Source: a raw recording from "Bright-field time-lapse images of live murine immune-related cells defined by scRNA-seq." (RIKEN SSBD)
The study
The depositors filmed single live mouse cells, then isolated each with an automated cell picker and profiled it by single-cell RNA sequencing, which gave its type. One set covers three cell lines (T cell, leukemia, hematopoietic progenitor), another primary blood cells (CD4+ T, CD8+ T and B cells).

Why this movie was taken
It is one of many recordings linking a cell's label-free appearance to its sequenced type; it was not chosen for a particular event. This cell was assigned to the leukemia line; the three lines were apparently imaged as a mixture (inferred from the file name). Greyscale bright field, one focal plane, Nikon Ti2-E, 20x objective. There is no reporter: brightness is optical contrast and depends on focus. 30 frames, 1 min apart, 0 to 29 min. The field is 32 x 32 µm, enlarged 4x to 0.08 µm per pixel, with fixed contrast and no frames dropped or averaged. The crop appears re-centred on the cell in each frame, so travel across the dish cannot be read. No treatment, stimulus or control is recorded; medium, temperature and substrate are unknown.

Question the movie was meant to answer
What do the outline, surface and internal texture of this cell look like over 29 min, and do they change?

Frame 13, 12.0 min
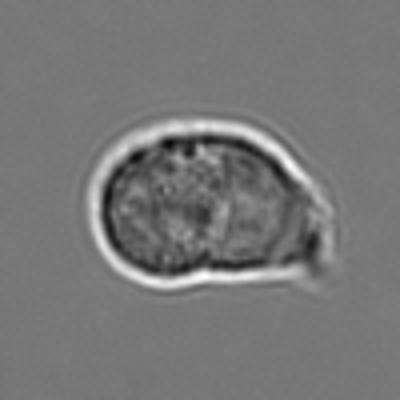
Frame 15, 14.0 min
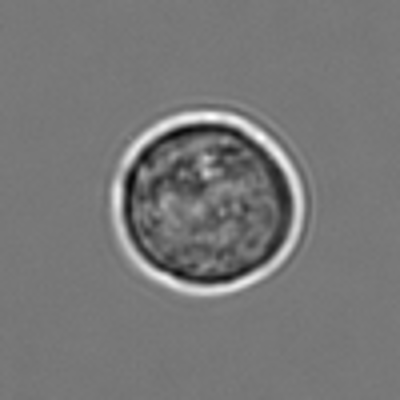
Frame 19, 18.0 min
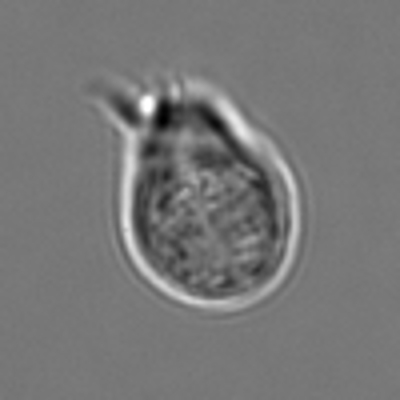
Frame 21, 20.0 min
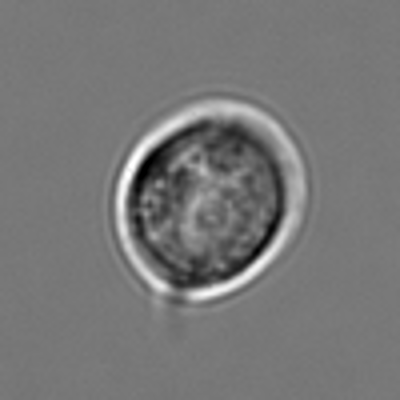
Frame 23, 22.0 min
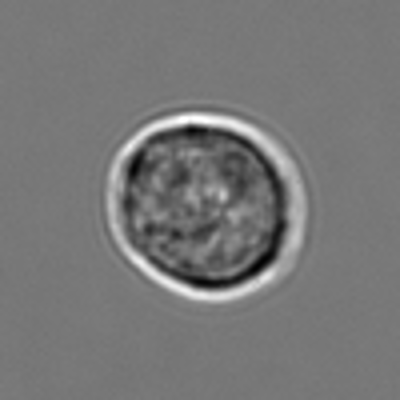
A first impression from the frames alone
When the two-part interior is visible, the ragged pole forms on the smoother, granule-poor end: a possible lasting internal axis. Seen: at 11-12 min and again at 25-29 min, the taper or tuft lies on the smoother half and the granular half fills the rounded pole. The narrower lobe at 1 min is also the smoother one, though it has no tuft. Inference: the axis may be stored inside the cell and tumble with it, which would revise my summary's 'polarity without a lasting axis'. In crawling lymphocytes the nucleus usually lies ahead of the organelles and centrosome, which sit toward the uropod. If the smooth part is the nucleus and the tuft a uropod, this cell is back to front. So either the tuft is a leading ruffle, the rounded granular domain (about 10 µm across at 0 and 29 min) is the nucleus, or the order is unusual. Counter-evidence: at 17-18 min the tuft jumps by more than a third of the edge while the coarse granules barely turn.

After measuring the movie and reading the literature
Ragged tuft marks where the cell just moved
A mouse leukemia cell's ragged tuft lies on its smoother half in only two stretches of the movie, so a lasting internal axis is not supported, while travel recovered from the background shows the tuft pointing the way the cell had just moved in 12 of 15 frames (clear in two of three such cells), more like a front than a tail.

No DNA dye or uncropped fast imaging exists, so what the two domains are, and whether the tuft drives movement, is untested.

The first reader saw a two-part interior with the ragged pole on the smoother part, and asked whether the cell keeps an internal axis and is built back to front.

The picture is real in places. In frames 12-14 and 24-30 a curved bright boundary often divides a rounded granular domain from a smoother lobe, which in 24-29 holds dark round bodies. Measured as local contrast, the tuft half is clearly smoother in frames 13, 28, 29 and 30, four of the seven tuft frames relied on. Frame 12 is coarser on that side, 26 and 27 are near neutral, and frame 19 is strongly reversed. Across all tuft frames the preference is slight with hand marks and absent with automatic marks, and two other leukemia cells lack it. The support is two episodes in one cell. A lasting axis is not supported.

The back-to-front puzzle depended on not knowing where the cell goes. Faint background outside the cell can be registered: steps close within a pixel in 28 of 28 checks, and debris in a sister movie moves with that background. The cell covers 47 um for a net 3 um. Its tuft points along the step just completed in 12 of 15 frames and 5 of 6 episodes, better than any other time shift; for steps above apparent jitter it is 5 of 5, and the far edge follows in 11 of 15. A second cell agrees in 13 of 14 frames. A third, 7 of 10, fails the test. Frames 9, 12 and 30 oppose the pattern here, automatic marks weaken it to sixth of 29 shifts, and the next step shows no consistent link.

So the tuft more probably lies at the front of a brief lurch than at a trailing uropod; that is inference from one-minute frames and hand marks in three cells. If the smooth lobe is nucleus, this is the ordinary leukocyte order (PMC12307229). If it is cytoplasm thinned by stretching, its smoothness needs no polarity explanation.

Restless protrusion with an oscillating nucleus and no net travel is already described in a lymphoma line (PMC9763939). The record is silent and no linked paper was found. What is left as new is small: the tuft-to-step count, clear in two of three cells.

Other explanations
1. Lasting internal axis, tuft always over the smooth half (about 8%). For: frames 13 and 28-30; tuftless frame 2 by eye. Against: frame 19 reversed, 12, 26 and 27 not smoother, ranks near chance, not repeated in 2 cells.

2. Thickness or focus: a drawn-out end is thinner and shows less contrast (about 15% as the whole account; may coexist). For: the clearest smooth frames are tapered and coarse scales favour it most. Against: frame 19 is tapered yet coarse; frames 24-25 show boundary and dark bodies with little taper.

3. Tuft is a uropod or retraction tail and the cell is back to front (about 12%). For: spiky shape, rounded opposite pole, frames 9, 12 and 30, and 3 of 10 frames in plate4_7. Against: 32 of 39 preceding steps toward the tuft.

4. Cell is pulled or rocked passively, or the tuft adheres and reels it in (about 5%; not separable at 1 min).

5. Separate question of identity: the rounded granular domain is the nucleus and the smooth lobe is organelle-poor cytoplasm with vacuoles (about 35%, against nucleus in the smooth lobe). Cannot tell without dye.

6. Lab-fixed optical asymmetry: against, smooth direction scatters here (resultant 0.16).

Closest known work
Nearest: PMC9763939 (opened as passages), B-cell leukemia and lymphoma lines under confinement. Nonmotile MINO cells protrude continuously, the nucleus oscillates, track length is long and the cells stay in place, much like 47 um path and 3 um net here. Differs: human lines, confined; the passages read do not compare tuft side with interior or preceding step.

PMC12307229 (opened as passages): leukocytes usually carry the nucleus forward with centrosome and organelles behind, and reverse this in dense surroundings. Differs: labelled dendritic cells, directed migration.

PMC7010256 (opened as passages): CLL cells polarise spontaneously into leading edge and uropod. Differs: no internal order or minute-scale switching in the passages read.

PMC3212573 and PMC10553818 (abstracts only): pseudopods that walk, glide and swim; reorientation by negative feedback at the front.

Left as new: only the tuft-to-preceding-step count in this mouse line, clear in 2 of 3 cells.

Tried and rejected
Plane-fit texture gradient: weak (r2 mostly below 0.2), replaced by half-against-half ratios with a rotation null. Automatic tuft detection (100 px or more): wrong by eye in frames 18, 22 and 24; results given both ways. Following step as partner: no consistent link. Lab-fixed texture bias: rejected here.

Could the processing have made it? Re-centring hides travel; it was restored from the background and corrected for in-crop centroid shift, and the far edge was checked. Stage jitter and cell movement cannot be fully separated, but jitter has no reason to follow the tuft, and large steps agree in 17 of 20. Frames were not averaged or projected; 4x enlargement adds no detail, so fine-scale texture (sigma below about one native pixel) is weak evidence. One focal plane makes texture focus-dependent.

Hand marks: main and plate4_7 angles were set before tufts were compared with travel, plate16_93's after its automatic result was known; in plate4_7 ambiguous frames were left out. No independent scorer.

